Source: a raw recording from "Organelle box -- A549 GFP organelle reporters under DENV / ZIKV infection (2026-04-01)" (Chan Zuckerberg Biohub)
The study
Live A549 human lung adenocarcinoma cells, each well carrying one GFP-tagged organelle marker (SEC61B, TOMM20, EEA1 or CLTA), were imaged in 3D on a spinning-disk confocal every 6 h, uninfected or infected with Dengue or Zika virus, in two replicate wells each. For SEC61B there are 18 Dengue, 17 Zika and 18 uninfected fields.

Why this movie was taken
It is one field of this collection, from Zika well A5, not chosen for what it shows. Left: GFP-SEC61B (endoplasmic reticulum), a maximum projection that may not span the whole cell depth, reduced in size, gamma 0.7, brightest parts can saturate. Right: label-free phase of the same field, one plane. There are only 4 frames, at 0, 6, 12 and 18 h after the first; filming began an unspecified few hours after virus addition, and the dose is not given. Scale 0.352 µm per pixel. No channel reports which cells are infected. Bleaching, drift and focus are uncorrected, and cells can move, divide or detach unseen between frames.

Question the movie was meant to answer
Does the distribution or brightness of the ER marker, or the form and number of cells, change over 18 h in a Zika-exposed well, and in which cells?

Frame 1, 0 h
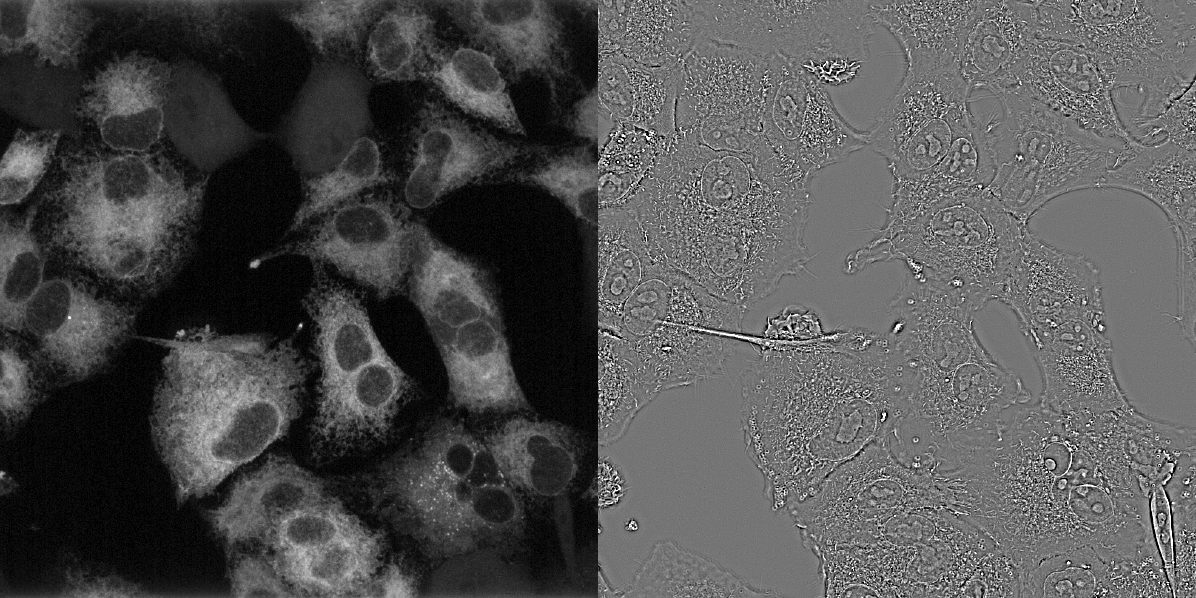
These A549 cells carry GFP on SEC61B, a tail-anchored subunit of the translocon that feeds new proteins into the ER, so the signal follows the ER and the continuous outer nuclear membrane. That membrane is also Zika's workplace. In other studies, the viral polyprotein is made and cut there, and nonstructural proteins invaginate the ER into replication vesicles. In infected glioblastoma cells the central ER, seen with this same marker, condenses into a dense crescent beside the nucleus that overlaps viral double-stranded RNA [PMC7708840]. The experiment asks whether such remodelling, or cell loss, emerges here.

At this point most cells keep an ordinary ER: dense sheets near the nucleus, a fine network thinning toward the edge, and a clear nuclear rim, as in the large spread cell and its binucleate-looking neighbour in the close-up. Two cells near the top show only faint, even signal, probably because they express little or no tagged protein. One cell low in the field differs, with weak reticular signal, bright puncta and several rounded marker-free compartments. Each is rimmed by SEC61B, and phase shows a nucleolus-like body in most of them, so they are more likely nuclear lobes or micronuclei than vacuoles. Phase shows a spread, incomplete monolayer, with a few compact, granular bodies that are probably dying cells or remnants.

Several nuclei are lobed or indented, but A549 nuclei vary anyway. Because infection began before filming and is unreported, this is not an uninfected baseline, and no cell can be called infected.

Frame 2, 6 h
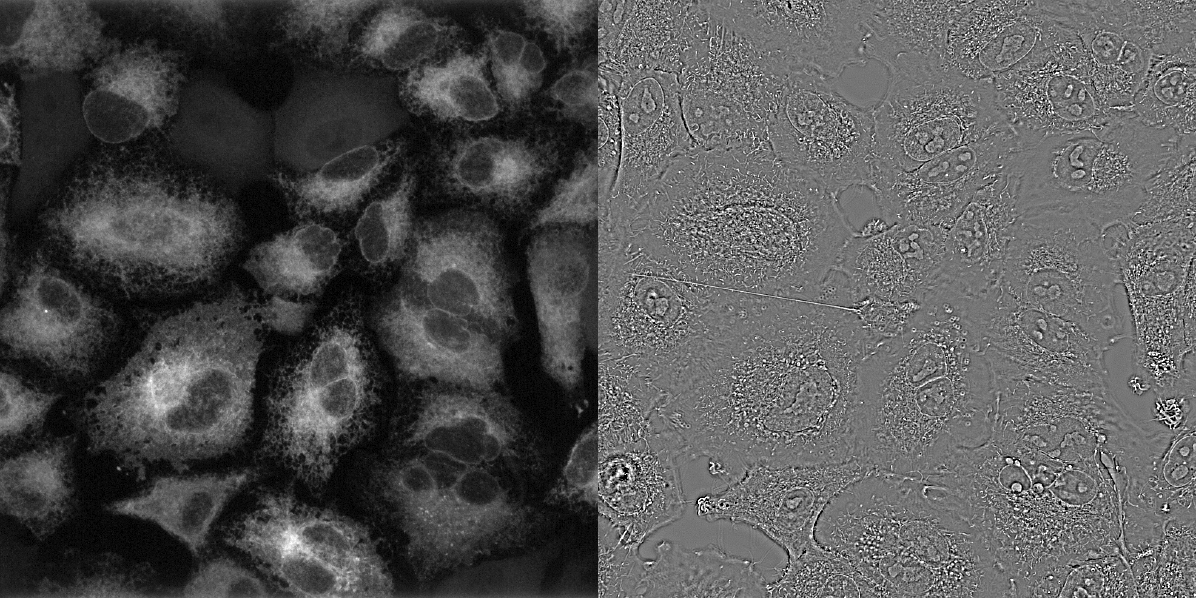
In at least two cells the ER has become uneven, with membrane gathering beside the nucleus. The large spread cell had a fairly even ER at 0 h. It now holds a bright SEC61B mass in the concave side of its nucleus, while its peripheral ER remains. A cell at the lower edge has a similar bright patch. In both, the brightest ER has risen from about 2.4 to about 4 times the cell's typical ER signal. This is where flaviviruses are known to concentrate remodelled ER, so early Zika replication is a plausible guess. Ordinary clustering around the centrosome, or a thicker region in the projection, could look the same.

The binucleate-looking neighbour shows denser ER near its nuclei and a more open peripheral network, but no such rise in contrast, and may simply reflect flatter spreading. The cell with several nuclear lobes survives, each lobe still outlined by nuclear membrane, and its puncta are less conspicuous. The two faint cells stay faint, supporting low expression.

Cells have spread or moved into much of the open ground, so there is no sign of widespread loss so far.

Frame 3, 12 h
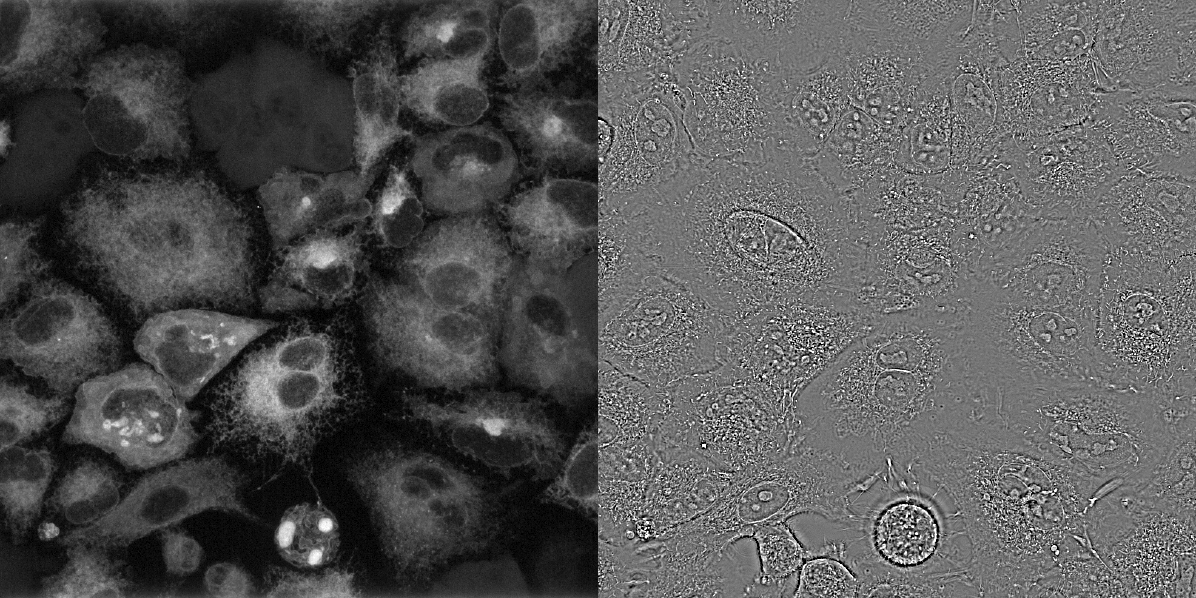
ER remodelling has spread through part of the population. At least six further cells, mostly toward the upper right and centre, now hold a compact SEC61B mass, often set in a nuclear concavity. Such sharp condensation in so many cells makes ordinary centrosomal clustering or projection thickness less convincing than at 6 h; in two uninfected fields at this time, interphase cells show no such spread. Zika replication gathering ER membrane is the likelier cause, though unproven without an infection marker.

Where the large cell with the earlier mass lay, two smaller adjoining cells now carry bright clumps in otherwise smooth, less reticular ER. They are probably its daughters from an unseen mitosis, with the mass now in pieces. Smooth ER with a bright clump is not specific to infection, since one mitotic-looking uninfected cell shows it too. Near the other early-mass cell's position, a cell, probably the same one, has rounded up with several intense SEC61B bodies; retraction fibres in phase fit either mitosis or early death.

Division continues elsewhere. The two faint cells have become a touching group with four nuclei, most simply because both divided. The response is uneven: the binucleate-looking cell keeps an open network and the large oval cell an even ER, so they may be uninfected or at an earlier stage.

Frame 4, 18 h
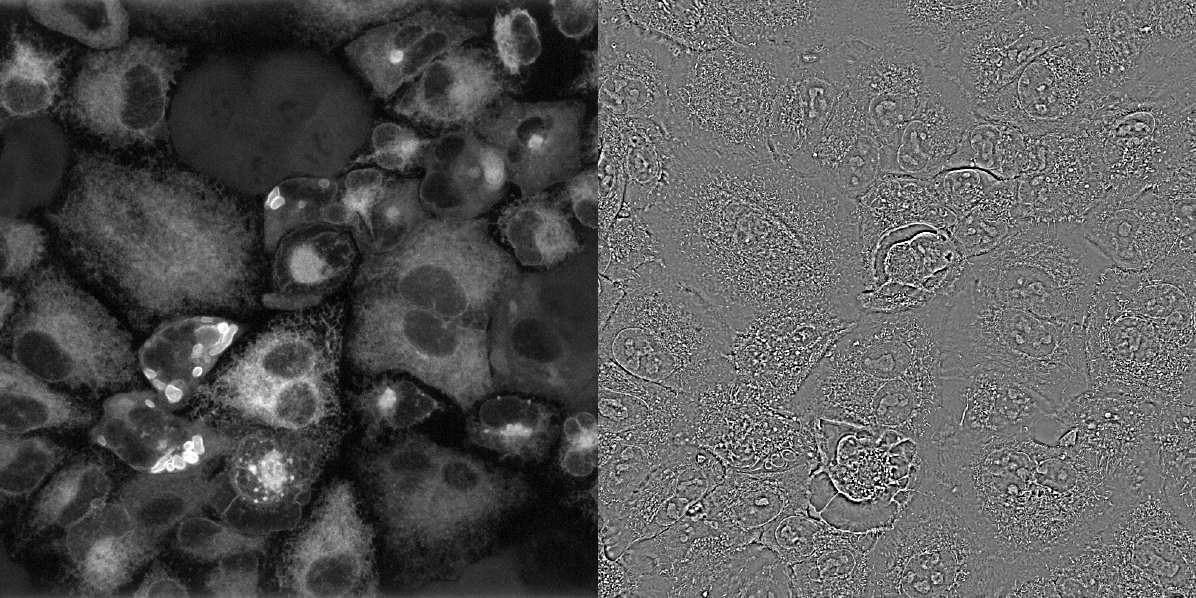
The ER is now collapsing in several cells, beyond the earlier gathering. In the two probable daughters the already smooth ER has thinned, to about half its earlier signal or less in most places, while their clumps have become bright-walled, marker-rimmed bodies, mostly 2–6 µm across, near the cell edge. Some appear in phase as round outlines, so they are real compartments, probably swollen cisternae or stacked membrane. A third cell, below the faint group, also carries such bodies. Above the binucleate-looking cell, a cell with a juxtanuclear mass has shrunk. Its peripheral reticulum is gone, leaving one large, dimmer SEC61B body and thin membrane around marker-poor spaces, while phase shows a sharply raised, retracted edge.

The cell that was round at 12 h is probably the one now holding a granular mass, scattered puncta and bleb-like outlines; no daughter pair is evident, so death looks likelier than mitosis. Zika is known to cause ER-derived vacuolation and death [PMC6971992], which fits here. Excess SEC61B can itself bundle ER, though a large N-terminal tag prevented this in other cells [PMC6019657], and most cells in two uninfected fields keep ordinary ER at this time, so overexpression is a weaker sole explanation.

The binucleate-looking, large oval and multi-lobed cells keep ordinary ER, and the field remains well covered, so damage is cell-specific. Without an infection marker, causation remains unproven.

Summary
SEC61B marks the ER, the membrane system that makes secretory and membrane proteins, and the nuclear envelope continuous with it. In other studies, Zika folds this same membrane into replication compartments beside the nucleus [PMC7708840]. At 0 h most cells had a dense perinuclear ER, a fine peripheral network and a clear nuclear rim. By 6 h at least two cells had gathered ER next to the nucleus, one of them in a nuclear concavity. By 12 h at least six more held compact masses. Two probable daughters of the first cell carried several clumps in smooth ER, and another cell had rounded up around intense SEC61B bodies. By 18 h the daughters' clumps had become bright-walled bodies, a third cell had similar ones, a cell with a juxtanuclear mass had shrunk and lost its peripheral network, and the rounded cell had probably become a blebbing, disorganised one. Neighbours, including the binucleate-looking cell, kept a reticular ER throughout, two faint cells apparently divided, and the monolayer stayed well covered.

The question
Largely answered for distribution, partly for cause. ER distribution clearly changes, in a growing subset of cells: it is first suggestive at 6 h, convincing at 12 h, and accompanied by shrinkage and probable death in a few cells at 18 h. SEC61B becomes locally brighter in the masses, but total brightness per cell cannot be judged because of projection and some saturation. Cell number shows no obvious collapse; growth and movement into open ground could hide losses. Comparison fields support a link with virus exposure. Two uninfected fields, one per well, kept ordinary ER in nearly all cells through 18 h; exceptions were mitotic-looking cells and one unusually bright cell. Two fields from the other Zika well and one Dengue field developed the same juxtanuclear masses. The remodelled cells are the best candidates for infected ones, but there is no infection marker and no known dose, and only a few fields were compared, so this does not show which cells were infected or that replication caused each change.

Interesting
1. The two probable daughters share the same ER phenotype, but this need not be inherited. A third cell here, and single cells with no evident division in the other Zika well, reached similar bright-walled bodies, in the other well after a juxtanuclear mass and then smooth ER. A common late stage of remodelling is therefore the simpler reading. Kinship is moderately likely, since mitosis was unseen. Imaging every 10–15 min with a Zika reporter would separate stage from inheritance.

2. The daughters' ER is already smooth at 12 h and much thinner by 18 h, while phase still shows them spread and granular. Network loss may therefore precede detachment. The bright-walled bodies, mostly 2–6 µm across, could be viral membranes, swollen cisternae or membrane stacks. They recur in all three Zika fields examined and in neither uninfected one. The change is clear, its nature uncertain. Correlative electron microscopy with NS3 or dsRNA staining, plus uninfected reporter cells, would separate these.

3. The two faint cells, separated by a boundary at 6 h, become a group with four nuclei at 12 and 18 h. Two ordinary divisions explain this best: steps in the faint signal still separate parts of the group at 18 h, so fusion is unlikely, although the left pair of nuclei is not clearly divided. If so, weakly labelled cells in this well were still proliferating. A plasma-membrane dye and a nuclear marker in 3D would decide.

